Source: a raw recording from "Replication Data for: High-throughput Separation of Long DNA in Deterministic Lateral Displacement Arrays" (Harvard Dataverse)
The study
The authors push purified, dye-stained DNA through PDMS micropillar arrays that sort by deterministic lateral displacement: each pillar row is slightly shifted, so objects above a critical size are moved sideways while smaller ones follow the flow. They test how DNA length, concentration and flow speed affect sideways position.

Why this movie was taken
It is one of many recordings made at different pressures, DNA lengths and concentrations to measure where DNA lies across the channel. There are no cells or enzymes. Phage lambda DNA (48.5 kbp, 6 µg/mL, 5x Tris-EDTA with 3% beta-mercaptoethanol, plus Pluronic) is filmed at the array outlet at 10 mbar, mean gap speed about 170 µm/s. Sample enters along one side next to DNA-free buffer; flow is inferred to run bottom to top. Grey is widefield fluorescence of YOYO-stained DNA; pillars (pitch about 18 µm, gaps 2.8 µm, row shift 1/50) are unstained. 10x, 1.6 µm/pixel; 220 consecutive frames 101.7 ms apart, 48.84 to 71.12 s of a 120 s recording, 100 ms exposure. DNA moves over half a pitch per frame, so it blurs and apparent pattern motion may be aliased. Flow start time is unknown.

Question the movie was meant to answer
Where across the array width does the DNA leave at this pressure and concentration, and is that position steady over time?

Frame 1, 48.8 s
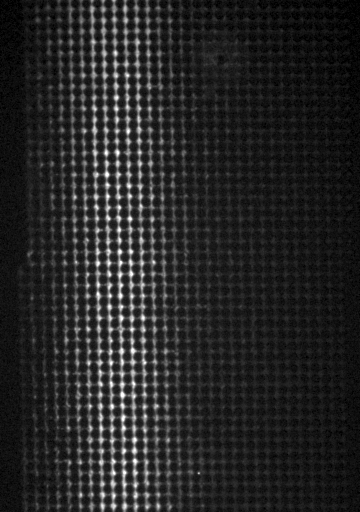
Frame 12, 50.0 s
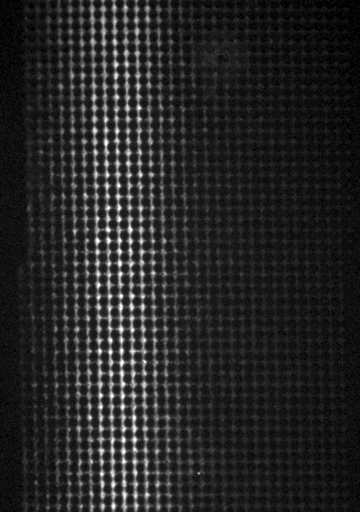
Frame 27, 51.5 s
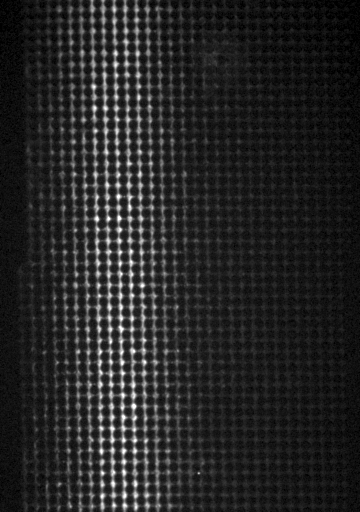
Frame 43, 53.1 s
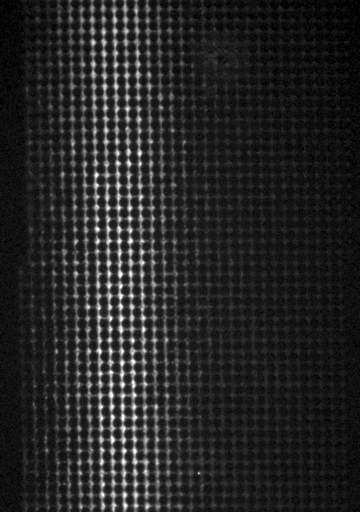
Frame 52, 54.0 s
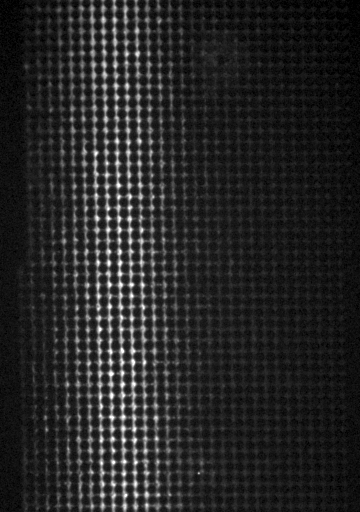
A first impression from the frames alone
Sparse, grainy DNA lies beyond the band's sharp edge and may be a separate, more strongly bumped population. Seen: the main band ends in a steep drop between two neighbouring lanes on the near-wall side, but lanes beyond it still carry separate bright points that move downstream. These junctions vary by 25-40% over time, against 11-13% in the core. Columns lean toward this wall, so bumped DNA is carried that way. Inference: if fully bumped single lambda coils set the sharp edge, DNA beyond it must have entered closer to this wall, been displaced more, or strayed near the wall. Established: lambda DNA has cohesive ends and can join into multimers, which would be larger and brighter. The array could thus be separating a minor multimer or clump fraction inside a nominally single-length sample. Low coil numbers alone could also make this flank grainy, so brightness per object is the deciding measurement.

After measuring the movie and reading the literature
A few brighter specks beyond the DNA band
In two recordings of a pillar device that pushes large DNA further sideways, the sparse DNA beyond the band's sharp front edge is mostly ordinary-looking specks plus a small share that are about two to four times brighter, but what those are was not tested, and the edge stays in the same lane at both pressures, so it probably belongs to the device.

The array pushes large DNA sideways, so DNA nearest the left wall has been displaced most; the band moves away from that wall as pressure rises. Is the DNA beyond the band's sharp left edge a different kind of object? The decisive tests, measuring length or reheating the sample, cannot be run on these movies, so the cause stays untested.

The observation holds. A real step lies between two lanes (39.5 to 64.0), and beyond it separate points move downstream. Raw grain is not special: the opposite flank fluctuates nearly as much relative to its mean.

Brightness per object was measured as the covariance between successive frames, which camera noise cannot produce, divided by background-subtracted mean. At 10 mbar it is 68 beyond the edge, 55 in the core, then 42 and 28 on the far flank; at 20 mbar it is 100, 60 and 41. A short-range window keeps the asymmetry, so loose bunching is not the cause. The first reader's refutation test, equal ratios on both flanks, is therefore not met.

Several results cut against a separate, more strongly bumped population. The lanes right beside the wall are dimmer per object than the core (33 at 10 mbar; 13 and 50 at 20 mbar). The excess over the core at 10 mbar is only about 1.2-fold. The edge stays in the same lane at both slow pressures although the peak shifts by six lanes, and objects on its two sides do not differ measurably, so it probably reflects the device or inlet. Isolated tracks have nearly equal medians on both flanks, without a doubling peak.

What remains is a minority bright tail: 11 of 163 isolated tracks against 0 of 80 at 20 mbar, and 6 of 39 against 1 of 61 at 10 mbar, the brightest 3-4 times the median. Without the isolation filter the 20 mbar contrast holds (15/209 against 1/129), but the 10 mbar one does not (12/52 against 17/114), because one right-hand lane is crowded. At 200 mbar no bright objects appear on the displaced side, a weak negative because of smear.

The best reading is ordinary size sorting within an imperfectly uniform sample, with fragments or faint material on one flank and a few larger, clumped or closely paired objects on the other. Multimers are plausible but unproven: the authors heated and quenched the DNA to remove concatemers. Uneven staining and unresolved pairs remain open.

The nearest paper opened is the source itself, which sorts known lengths in this device; its text describes no per-object brightness. What is left as new is a modest, two-movie observation within one nominal length.

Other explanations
1. Low object number alone (about 20% as the whole story). For: raw SD/mean is nearly as high on the right flank; median isolated brightness is about equal; wall lanes are not brighter. Against: flanks of similar signal differ (10 mbar lane 42 vs 196, 83 vs 29; 20 mbar lane 97 vs 263, 100 vs 32).

2. Faint short fragments or a smooth pedestal on the right flank only. Very likely part of the right-hand fall, and at 10 mbar perhaps most of the left/right difference. It does not explain 20 mbar lanes 53-108 (93-119) above the core (about 60).

3. Several molecules travelling close together, or transient 'super-molecules' (about 25% for the bright tail). For: kymographs show bunches; 10x cannot resolve them; the 10 mbar tail depends on the isolation filter. Tested: a short covariance window keeps the asymmetry (20 mbar left 75-96, core 43-51, right 17-25), so bunching beyond about half a pitch is not the cause. Closer pairs remain possible.

4. Uneven YOYO staining (about 15%). For: continuous staining variation is documented (PMC3799460). Against: 2.8-3.8x the median is a lot, and staining at 50 C in high salt was chosen to even it out.

5. Camera noise, illumination, saturation, bleaching (under 5%). Camera noise is uncorrelated between frames; saturation affects the core only and could lower its value slightly.

6. Different speed or compactness near the wall. Frame lags are similar across most lanes; compactness was not tested.

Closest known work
Nearest opened: PMC9611613 (source paper). Same device; longer DNA (T4 166 kbp vs lambda 48.5 kbp) is displaced further and short fragments are left behind. Left as new: per-object brightness across the outlet within one nominal length, showing a minority bright tail on the displaced flank. Others: PMC7770818 (DLD review, DNA passages read): DNA separation in such arrays is established; no multimer impurity in those passages. PMC3799460 (opened in part): YOYO staining varies continuously between single molecules, supporting a rival; no displacement. PMC10603618 (opened, word search only, no match) and PMC10893274 (abstract only): DNA waves in pillar arrays. PMC13118485 (abstract only): DLD sorting of microspheres and their clusters, the same idea with beads.

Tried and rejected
Third-to-second cumulant ratio (about 115 near wall vs about 45 right): same direction, but saturation distorts the core. Spot detection: dense lanes cannot be isolated. Bimodal monomer/dimer histogram: not seen. The edge as a boundary between object classes: not supported. A gradient rising all the way to the wall: rejected, wall lanes are dimmer. 200 mbar as a replicate: its band has slow streaks (values 300-950, wide window far above narrow), so it cannot be read per object. Processing: the movie is a 22 s excerpt of 120 s, 8-bit, gamma 0.7, 0.5 px smoothing, widefield projection through the channel depth. Smoothing and gamma act alike on both flanks and could not make the asymmetry. Projection and 10x resolution could merge two molecules into one bright speck. Rare bright objects from 22 s may not represent the full recording. The 110-unit track threshold hides faint objects and pulls the flank medians together.

